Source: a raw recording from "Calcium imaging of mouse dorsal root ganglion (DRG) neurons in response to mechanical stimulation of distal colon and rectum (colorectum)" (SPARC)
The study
The authors image DRG neurons in ganglia still connected to the colorectum, stimulating it mechanically (distension, mucosal shear) and then chemically (acidic hypertonic solution, inflammatory soup), to characterise colorectal afferents and map where they lie in thoracolumbar and lumbosacral ganglia.

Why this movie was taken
It is one of many recordings made across ganglia, mice and stimuli, not chosen for its content. It shows the L6 ganglion of a 20-week male (zymosan group, not explained further) live ex vivo. VGLUT2 sensory neurons express GCaMP6f, brighter when calcium rises; widefield. The stimulus, read from the file name, is fluid flow along the colorectal lining; its onset is not recorded. Only a small share of a ganglion's neurons serve the colon. Top: fluorescence, reduced in size. Bottom: same field, aligned, each spot's rise over baseline relative to its surroundings (black none, white 4%), lightly smoothed; it hides field-wide changes, and focus shifts, movement or debris can light it up. Rings or crescents there when tissue shifts are probably dust. 175 frames, one in 12 kept, about 35 s (timed from this mouse's other recordings); brief events can be missed. Scale not recorded.

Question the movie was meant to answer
Does calcium change in any neurons of this ganglion during the recording, and if so where, when and for how long?

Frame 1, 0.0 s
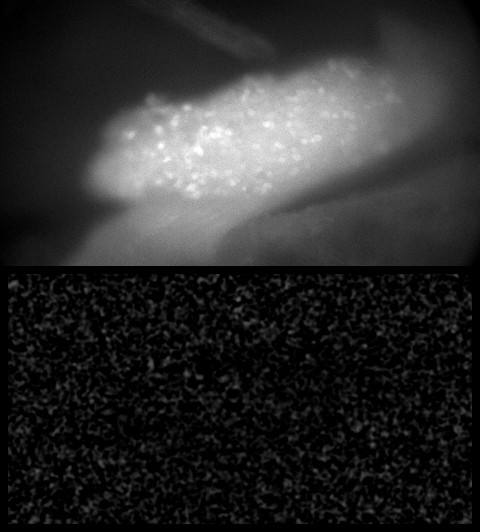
This L6 dorsal root ganglion houses the cell bodies of sensory neurons, each sending one axon branch to the periphery and another to the spinal cord. From other work, lumbosacral afferents reach the colorectum mainly through the pelvic nerve (PMC6288476). When flow shears the mucosa, mechanosensitive endings there can depolarise and fire; spikes that invade the soma open voltage-gated calcium channels, and GCaMP6f in the VGLUT2 neurons brightens as calcium binds it. In a similar preparation the signal usually returns to baseline within 1–2 s (PMC6513768). The soma therefore reports firing that begins far away in the gut, and because fewer than a tenth of L6 neurons serve the colon, only scattered single cells would be expected to respond.

At this moment the ganglion appears to be at rest. Dozens of round somata stand out against a hazy glow from deeper, out-of-focus cells and fibres, and dimmer nerve or root tissue continues from the ganglion. The brighter somata probably express more sensor, lie nearer the surface or hold higher resting calcium; brightness alone does not show firing. The relative-change map is mostly speckle, no stronger inside the ganglion than outside. The exceptions are a faint rounded patch near the lower margin and a small spot over a cell protruding from the upper margin, both weak and neither clearly a neuron above its baseline. Whether flow has begun is unknown.

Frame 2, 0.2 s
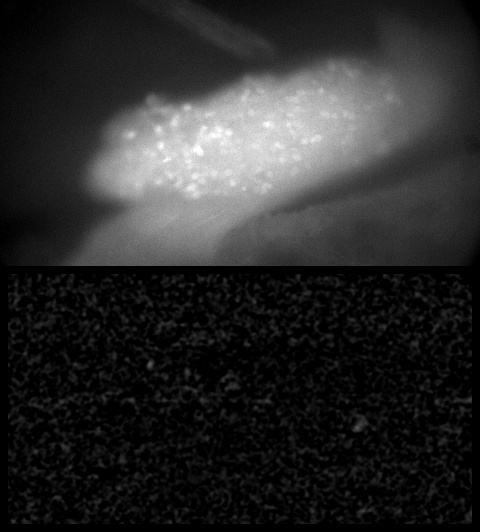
Most of the ganglion is still at rest, but the small patch near its lower margin, toward the end with fewer bright somata, now stands more clearly above the speckle. If this were a neuron, a few spikes reaching its soma might have let in a little calcium, or calcium might be at a different level from the cell's average baseline.

The rise is only around 1–2%, the patch is irregular, and no matching soma clearly brightens in the fluorescence. In other recordings of this ganglion a ring appears at the same place in the field even though the ganglion has moved, so dust shown up by a slight tissue displacement is the better explanation. The smaller spot over the protruding cell on the opposite margin is also weak and may be a bright cell edge displaced. Neither is evidence of a response to flow; a sustained rise confined to one soma would be more convincing.

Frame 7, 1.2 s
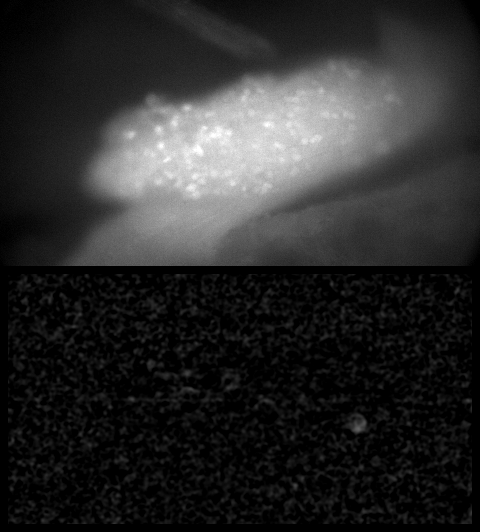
No neuron shows a convincing calcium rise over this second, and the best candidate now looks less like a cell. The patch at the lower margin has persisted and strengthened slightly, to perhaps 1.5%, but it has rounded into a ring with a darker centre and a heavier rim on one side. A soma filling with calcium should brighten across its body. A nucleus that excludes GCaMP6f could leave a dim centre, but this ring is more than twice as wide as the sharply focused somata, and no cell brightens there in the fluorescence. Rings of this kind recur at the same places in the field in other recordings of this ganglion, so it is almost certainly dust shown up by a slow tissue shift.

The spot over the protruding cell stays weak. The thin arcs among the bright somata are also edges of such fixed rings, not cells filling with calcium. If flow has begun, it has not visibly recruited neurons here.

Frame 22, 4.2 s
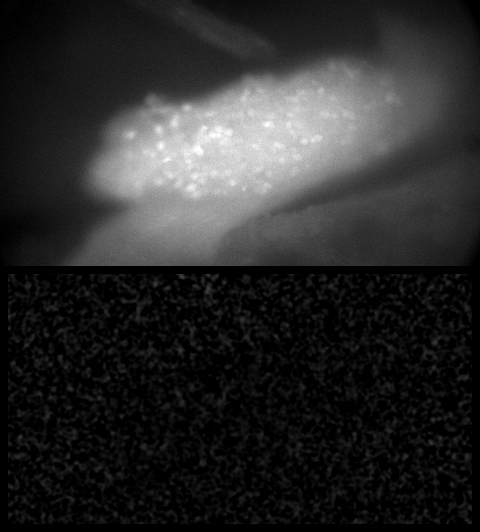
The ganglion still shows no convincing firing, and the lower-margin candidate has now lost most of its standing as a neuron. The patch stayed near 1.5–2% until about 2.2 s, looking more filled in than ringed at that point, and weakened by 3.6 s. By 4.2 s it had gone. A soma clearing calcium through its pumps could dim over such a time, but the faint arcs among the bright somata, the spot over the protruding cell and a thin straight line across the field all disappear by the same frame.

Separate neurons have no reason to fall silent together with a line that is not tissue. A shared cause fits better: the ganglion had been slightly displaced and probably moved back to its usual position, so fixed dust stopped showing as a difference. The somata keep their relative brightness throughout. Any flow along the mucosa has therefore left no detectable calcium response here so far, though brief transients could fall between samples.

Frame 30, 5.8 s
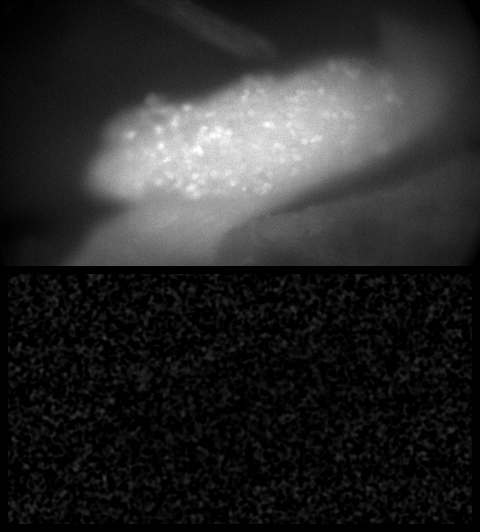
The ganglion remains quiet, with no soma showing a calcium rise that can be separated from noise. A thin arc beside the brightest cluster of somata stands slightly above the speckle at 4.4 s, weakens by 4.8 s and is essentially gone by 5.2 s. GCaMP6f can fade that quickly after a few spikes, but calcium entering a soma should light its whole body, and this arc lies on the lower edge of one of the dust rings that recur there in other recordings of this ganglion. A last small displacement of the tissue against fixed dust is therefore the likelier cause.

By 5.6–5.8 s a broad, very faint haze appears near the protruding cell on the upper margin. It stays below about 1%, is wider than a sharply focused soma and has no matching brightening in the fluorescence, so for now it probably reflects tissue position or focus; a deep, blurred neuron would need to strengthen and hold its shape to be credible. If flow is under way, it has recruited no visible afferent here.

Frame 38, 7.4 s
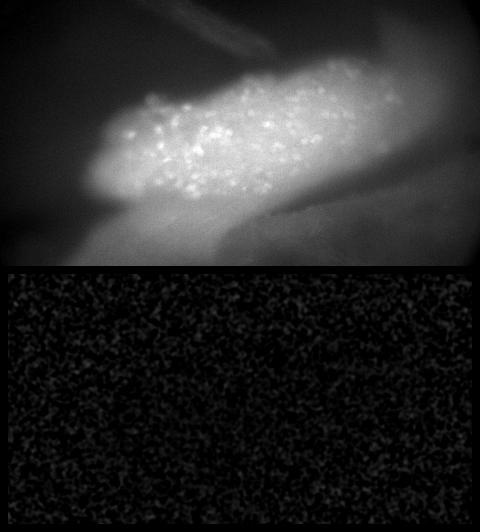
The ganglion stays essentially at rest. The faint haze near the protruding cell is still present at 6.0 s but has merged into the speckle by 6.4 s and does not return. It never strengthened or took on the outline of a soma, so it gives no support for a deep neuron firing; a slight change in tissue position or focus remains the likelier cause.

From about 6.2 to 6.8 s a very faint, soma-sized point rises by roughly 1% in the lower half of the ganglion and is gone by 7.0 s. A spike or two in a small cell could do this, but it is no stronger than the largest chance fluctuations elsewhere, so alone it is not counted as firing.

The bright somata keep their relative brightness. The speckle is, if anything, weaker over the ganglion than around it, as expected where more light reaches the camera, so a rise of a few percent in a focused soma should be detectable. A single spike in a deep neuron could still be diluted by the surrounding glow. Either flow has not begun, or it is not driving sustained firing in the neurons visible here.

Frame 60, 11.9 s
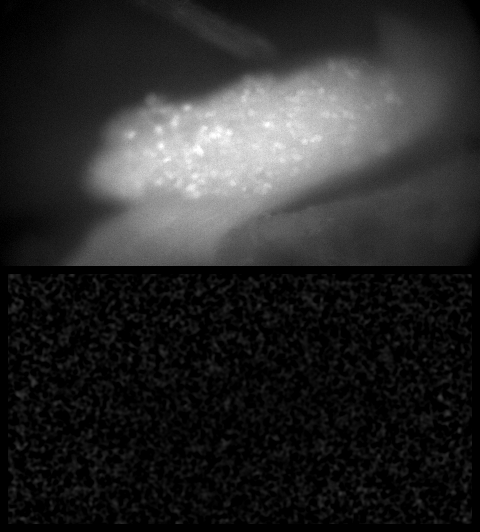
The ganglion stays silent through these 4.5 s, with no soma rising and holding above the speckle and the bright cells keeping their relative brightness. The strongest specks at 11.9 s lie in the dark surroundings near the edges of the field, where there are no somata, so they are noise rather than calcium.

The quiet says something about both ongoing and evoked firing. Most sensory neuron somata do not fire without input from their endings, and repeated spikes would make calcium build up faster than pumps remove it, giving a plateau lasting across several frames. None appears. In other work, zymosan in the colon can sensitise afferents and sometimes raise their ongoing discharge; no such activity is visible here, though what this animal received is not explained. Isolated spikes, or firing in deep or unlabelled neurons, could still go unseen, and flow may not yet have started.

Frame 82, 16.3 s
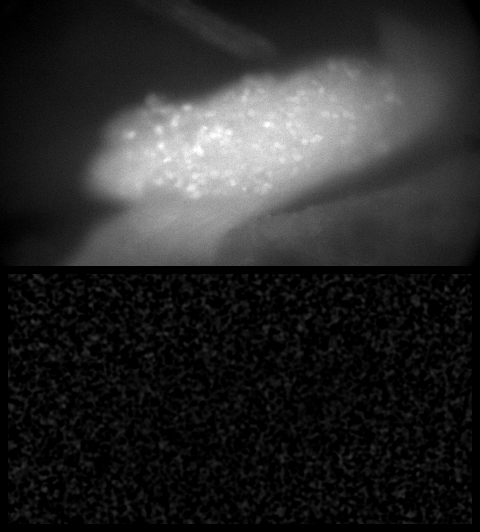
The ganglion remains silent from 11.9 to 16.3 s. No soma rises above the speckle, no speck clearly persists at the same cell from one sample to the next, and the bright somata keep their relative brightness.

With samples now 0.6–0.8 s apart, a lone spike's calcium could rise and largely clear unseen. A train lasting a second or more should still have left a soma-sized spot in at least one sample, so the quiet argues against sustained firing in the well-focused neurons. If flow is already on, the visible cells may simply not serve the stimulated patch of colon, or shear there may be below their threshold. In other work, some colorectal afferents respond to stretch but not to mucosal stroking, so silence here would not show that these neurons are insensitive to every mechanical stimulus. It is equally possible that flow has not started.

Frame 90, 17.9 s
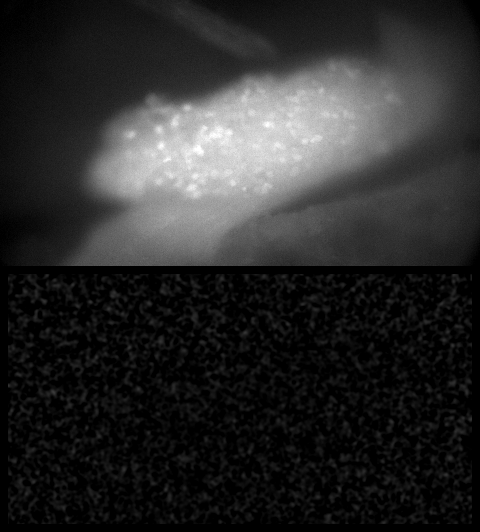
The ganglion stays quiet from 16.3 to 17.9 s, now about halfway through the recording. No soma rises above the speckle and holds there, and the bright cells keep their relative brightness. The slightly brighter specks change place from sample to sample, and some lie over the dark bath, so they are noise.

These samples are only 0.2–0.4 s apart, which makes the silence more telling than in the previous interval. A short burst's calcium usually takes around a second to be pumped and buffered away, so it should have marked the same soma in two or more successive samples. A well-focused neuron firing even a brief burst would therefore probably have been caught, whereas a lone spike or a deep cell could still be lost. Whether flow has started remains unknown, so this could be unstimulated rest or a lack of response among the visible neurons.

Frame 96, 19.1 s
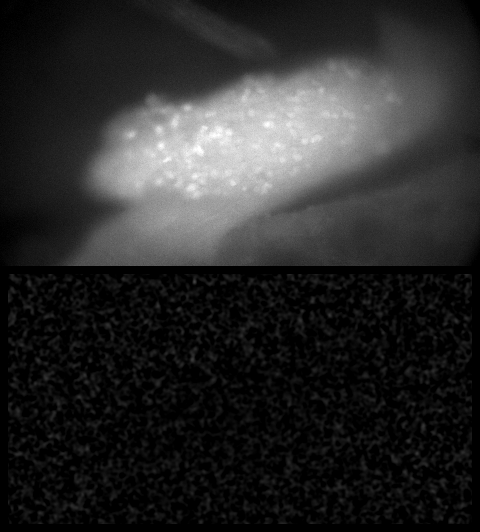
The ganglion remains quiet from 17.9 to 19.1 s. No soma rises above the speckle and holds there, and the bright cells keep their relative brightness. Calcium entry and clearance therefore appear balanced in the well-focused neurons, with no sign of the build-up that repeated spikes would cause.

At 19.1 s a very faint curved streak lies near the ganglion's upper margin, but it barely exceeds the speckle, does not fill a soma and was not there in the preceding samples. Chance alignment of noise or a slight shift of the tissue edge explains it better than an afferent firing. With samples about 0.2 s apart, a burst in a focused cell should have appeared in several of them, so the silence here extends the previous one. It still cannot separate unstimulated rest from flow that fails to recruit the visible neurons.

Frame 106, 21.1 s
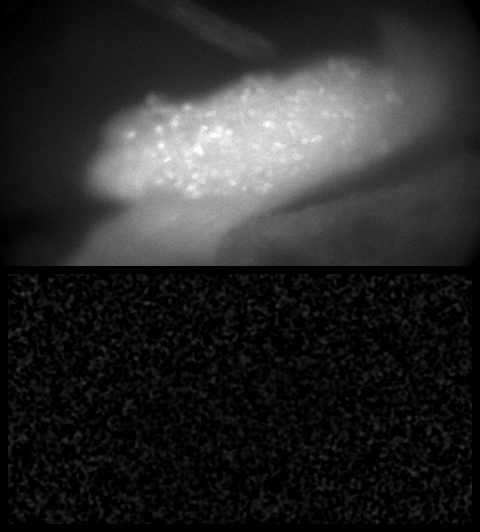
The ganglion remains quiet from 19.1 to 21.1 s, with no soma showing a convincing calcium rise and the bright cells keeping their relative brightness. The faint streak at the upper margin is gone by 19.5 s, which supports reading it as noise or slight tissue shift.

At 19.5 and 19.7 s a very faint, diffuse patch lies near the isolated bright soma at the ganglion's blunt end, and it is lost in the speckle by 20.1 s. A few spikes could produce calcium that clears this fast, but the patch stays under about 1%, is not confined to a soma and never stands clear of neighbouring noise, so it is not counted as firing.

Samples 0.2–0.4 s apart should have caught sustained discharge in a focused neuron. If flow is running, these cells probably either do not serve the stimulated mucosa or are below threshold; otherwise this is simply rest.

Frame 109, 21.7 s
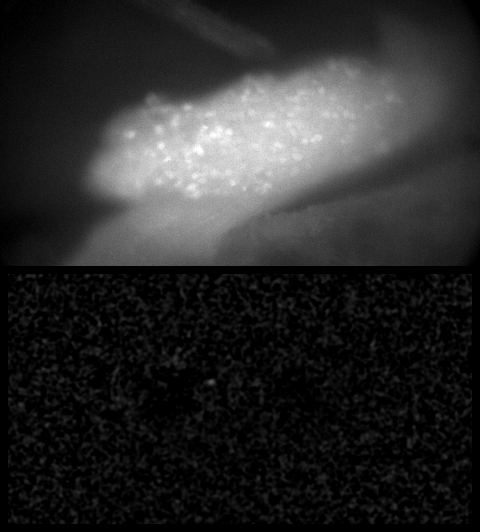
One soma-sized spot beside the brightest cluster of cells now gives the best candidate so far for a neuron firing. It is barely above the speckle at 21.3 s, clearer at 21.5 s and stronger again at 21.7 s, reaching about 1.5%. It stays compact and in one place, near a small soma on the cluster's upper side. A short train of spikes invading that soma could produce this climb, as calcium enters faster than pumps clear it. The soma's signal had already been creeping up by a fraction of a percent over the preceding seconds, however, so slow tissue drift may contribute.

By 21.7 s a broad, soft-edged patch over the neighbouring bright somata has sunk below its surroundings. Inhibition would not lower calcium across many resting neurons together within a fifth of a second, and the ganglion itself hardly moves at this moment. An out-of-focus object passing above the tissue and blocking its light is the likeliest cause. The spot was present before the shadow arrived, so the shadow did not create it. Whether flow has started remains unknown.

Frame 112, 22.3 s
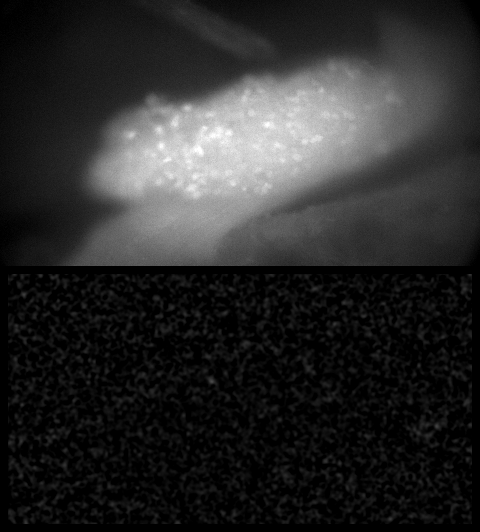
The small soma beside the brightest cluster may have fired a short burst and be clearing the calcium. Its spot stays compact at 21.9 s, weakens at 22.1 s and is still just above the speckle at 22.3 s. A climb over roughly 0.4 s followed by a slower decline fits calcium entering with a few spikes, then being pumped and buffered away, with no plateau to suggest continued firing.

The spot outlasts the dark patch over its neighbours, which has left the cluster by 21.9 s. A similar patch then lies farther along the ganglion, and at 22.1 s a bright haze appears beyond the lower margin, over the dark bath. Equal steps along one path show a single blurred object drifting across the field, darkening the bright tissue and brightening the dark bath, rather than a focus shift or any change in the neurons.

At about 1.5% the response remains tentative. It could be flow-evoked or spontaneous, and nothing here shows the cell serves the colon.

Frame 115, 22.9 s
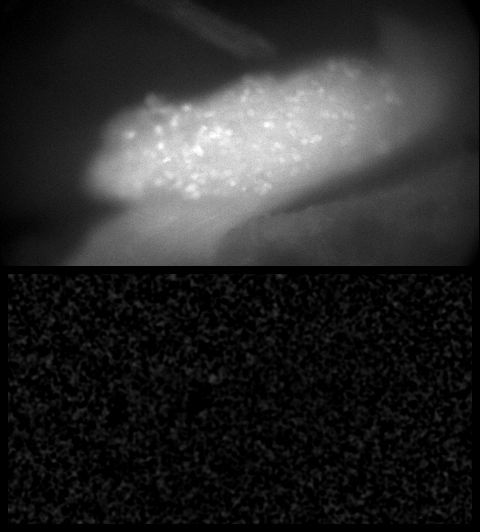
The small soma beside the brightest cluster still holds slightly raised calcium. Its spot is compact at 22.5 s and remains at roughly 1% or a little less through 22.9 s, fading and creeping toward the ganglion's upper edge by a fraction of a soma's width. After about 1.6 s this is within the 1–2 s that GCaMP6f usually takes to return to baseline in these somata (PMC6513768), so one short burst clearing slowly would be enough; a few further spikes topping up the calcium would look similar. The creep in position is not expected of a cell and keeps a contribution from tissue drift open.

The neighbouring bright somata do not rise with it, as expected if one neuron's own axon is driving the change. Small dark patches reappear toward the blunt end and over the nearby cluster at 22.9 s. They resemble the earlier passing shadow, only smaller and sharper, so more material drifting over the ganglion explains them better than any change in the neurons. No second neuron joins in, so whether flow is the trigger remains open.

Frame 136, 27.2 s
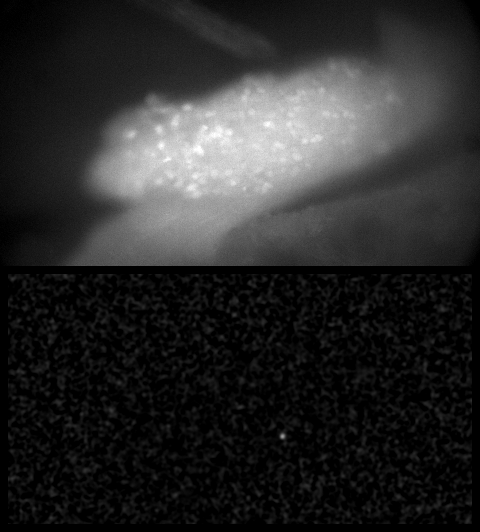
A second neuron now gives the clearest sign of firing in this recording. It lies in the lower half of the ganglion, well away from the bright cluster. Nothing stands out there at 26.0 s, but a compact spot the size of a small soma is faint at 26.2 s, clear by 26.4 s and reaches roughly 3% at 26.6 s. It holds at 26.8 s and is dimmer but in exactly the same place by 27.2 s. Spikes from this neuron's axon probably opened calcium channels in the soma over about 0.4 s, and pumps and buffers are now lowering the calcium. At the same soma a very faint rise of about 1% had passed between 6.2 and 6.8 s; it was too weak to count alone, but may have been a spike or two in this cell.

No neighbour darkens and no crescent forms, which argues against movement, and the drifting debris that crossed the ganglion earlier never stayed in one place.

The small soma beside the cluster is back in the noise by about 23.3 s, so its tentative rise lasted under 2 s. The two cells did not rise together, and neither event can yet be tied to flow.

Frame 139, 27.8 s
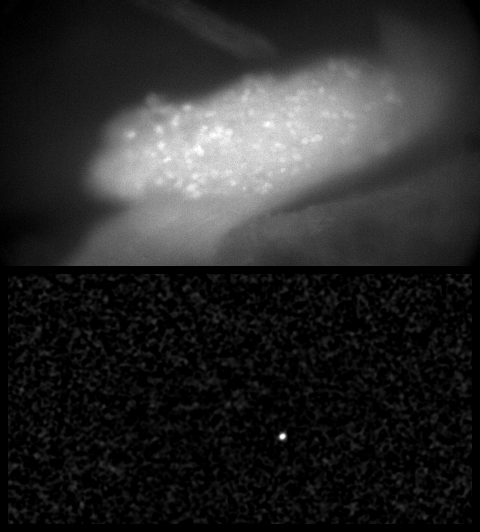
The second neuron, in the lower half of the ganglion, has fired again before clearing the calcium from its first burst. Its spot is dimmest at 27.2 s, slightly brighter at 27.4 s, and climbs through 27.6 s to 4% or more at 27.8 s, where the map saturates and may hide the true peak. A renewed climb needs fresh calcium entry, so more spikes probably reached the soma and added to the calcium left over. The previous note's picture of a soma simply recovering was therefore incomplete: the cell is firing in repeated bursts, or in one irregular train.

The spot stays compact and fixed while neighbouring somata remain in the noise, which strengthens the case for calcium over movement or debris. Repeated firing would fit an ending that is still being stimulated, such as by flow over the mucosa, but spontaneous bursting would look the same. No other neuron joins in, consistent with few colonic afferents here, though it does not prove this cell is one.

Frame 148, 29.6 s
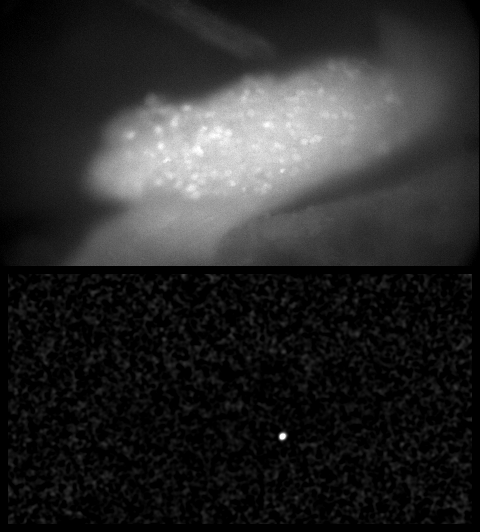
The second neuron, in the lower half of the ganglion, is still firing, and its soma has held raised calcium for at least 3 s. Its spot shrinks slightly between 28.2 and 28.6 s, then grows again by 29.4 s and is broader at 29.6 s than at 27.8 s. The map is saturated at its centre, so that growth suggests a higher peak without measuring it. Calcium from one burst would mostly have been cleared by now, so further spikes are probably arriving before pumps and buffers catch up, their rate dipping and then recovering.

A small bright soma now stands out at the matching place in the fluorescence, which makes movement or debris an unlikely cause. The rest of the ganglion stays in the noise; faint streaks near the bright cluster fill no soma. Such prolonged discharge in a single cell would suit a slowly adapting afferent under continuing flow, but spontaneous firing remains possible without a known stimulus onset.

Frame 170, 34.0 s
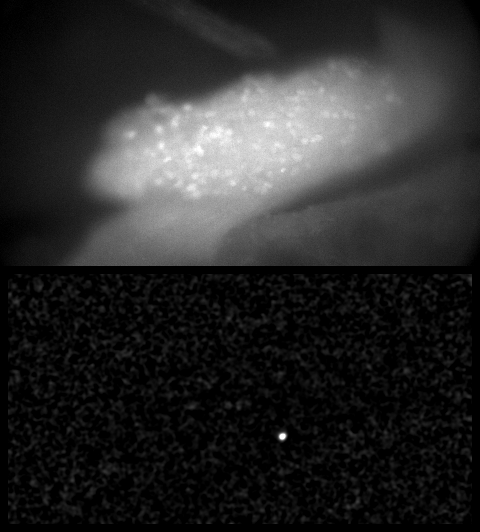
The second neuron, in the lower half of the ganglion, has now held raised calcium for more than 7 s. Its spot stays compact, fixed and saturated at its centre in every sample from 29.6 to 34.0 s, but the level is not flat: in the fluorescence the soma stands about 10–11% above its baseline until 31 s, sags to 8–9% around 32 s, and climbs back to 10–11% by 33.4 s. The recovery needs fresh calcium entry, so spikes are probably still arriving, with a lull followed by renewed firing, rather than one large load clearing slowly.

A third possible neuron lies in the upper part of the ganglion, away from the bright cluster. Its faint, soma-sized spot is clear by 30.4 s, strongest around 31.0–31.2 s at 1–2%, dips, brightens again at 32.0 s and has sunk back by 32.4 s. It stays in one place, and no dust ring recurs there in other recordings of this ganglion, so a few spikes explain it better than a focus shift; no sharply outlined soma is visible there, so it stays tentative. The weak specks along the bright cluster coincide with the edges of fixed dust rings and are not calcium. The sustained discharge remains confined to one cell, with its link to flow unproven.

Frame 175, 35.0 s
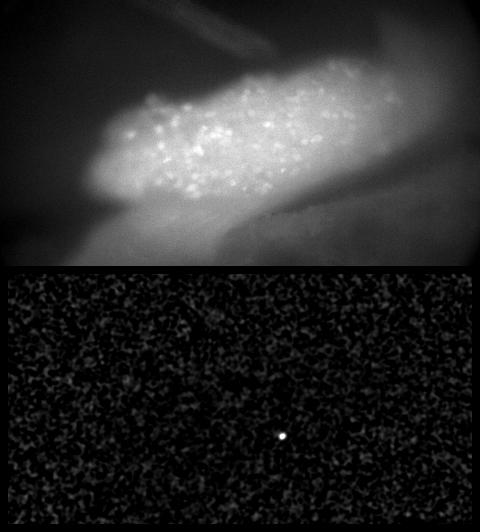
The second neuron, in the lower half of the ganglion, still holds raised calcium when the recording ends, about 8.6 s after its spot became clear. The spot stays fixed and saturated at its centre through 35.0 s but narrows, and the soma's fluorescence slips from about 11% above baseline to about 9%. Influx is probably easing so that pumps and buffers gain a little, much as in the earlier lull. Spikes are probably still arriving, and since no return to baseline is seen, the full duration is unknown.

No other soma joins in. The faint specks along the bright cluster are dust edges and are lost in the speckle by 35.0 s, when noise strengthens everywhere, including over the bath, so that is not calcium.

Overall, one neuron shows convincing, prolonged firing from about 26.4 s, while the soma beside the cluster and a spot in the upper ganglion each show a tentative rise of about 2 s. A colonic afferent driven by flow would fit the sustained discharge, but without a known onset spontaneous firing remains possible.

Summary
This L6 ganglion houses sensory neuron somata whose axons reach peripheral targets, including, for a few cells, the colorectum. Spikes from an ending that invade the soma open calcium channels, and GCaMP6f brightens until pumps and buffers restore resting calcium. For the first 21 s no soma fired convincingly. Faint patches and arcs, nearly all gone by 4.2 s, were mainly dust shown up by tissue displacement: rings recur at the same places in other recordings of this ganglion. From about 21.3 to 23.1 s a small soma beside the brightest cluster may have risen by 1–1.5%; the dark patches around that time were objects drifting over the tissue, but slow drift keeps this rise tentative. At 26.2–26.4 s a second neuron, in the lower half of the ganglion, began to rise, reaching about 3% at 26.6 s. Its calcium dipped by 27.2 s and climbed in steps at 27.8–28.0 and 29.6 s to about 11% above baseline in the fluorescence, sagged near 32 s, recovered, and was still about 9% up at 35.0 s. Repeated spikes probably outpaced clearance. From about 30.4 to 32.2 s a faint fixed spot in the upper ganglion may have been a third neuron.

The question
Yes: calcium changed convincingly in one neuron, in the lower half of the ganglion and away from the bright cluster. Its rise became clear at 26.4 s and lasted at least 8.6 s, with its end unrecorded. The frames at 26.6, 27.2, 27.8, 29.6 and 35.0 s show it best: the spot is compact and fixed, and a matching soma brightens in the fluorescence. A bump of about 1% at the same soma at 6.2–6.8 s is at noise level. The soma beside the cluster (about 21.5–22.9 s) and the upper spot (about 30.4–32.2 s, 1–2%) are possible further responders. The movie answers clearly for one cell and partly for the ganglion, since brief, weak or deep events could be missed. It does not show that flow caused any rise.

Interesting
1. The active neuron's calcium climbed in steps, with dips, to a sustained but uneven level. Its ending may have fired repeated bursts, or flow may have varied. In other work mucosal afferents are silent at rest and answer light stroking with a brief burst (PMC6288476), so more than 8 s of raised calcium would need continuing stimulation, another afferent class or sensitisation. The sequence is clear, the cause uncertain. Full-rate imaging with a recorded flow trace, and repeated trials with and without flow, would separate these.

2. A soma at the matching place was also active in other recordings of this ganglion. It was raised at the start of another shear recording and decayed over about 4 s. In one probable distension recording it rose around 11, 24 and 31 s, the last two times as the ganglion slipped back toward rest, probably at pressure release; in another it stayed flat. This suggests, without proving, that it serves the colorectum, perhaps sensing fluid movement more than held stretch. It was inconspicuous at rest, while the brightest somata did not respond, so resting brightness did not predict activity here.

3. No neighbouring soma visibly joined in during more than 8 s of raised calcium. In other work, colonic inflammation increases gap-junction coupling among the satellite glia that wrap DRG neurons, and this coupling appears to add to neuronal hyperexcitability (PMC4602093). There is no sign of spread between neurons here, though weak coupling could be missed. Comparing zymosan and control ganglia, with gap-junction blockers, would test this.

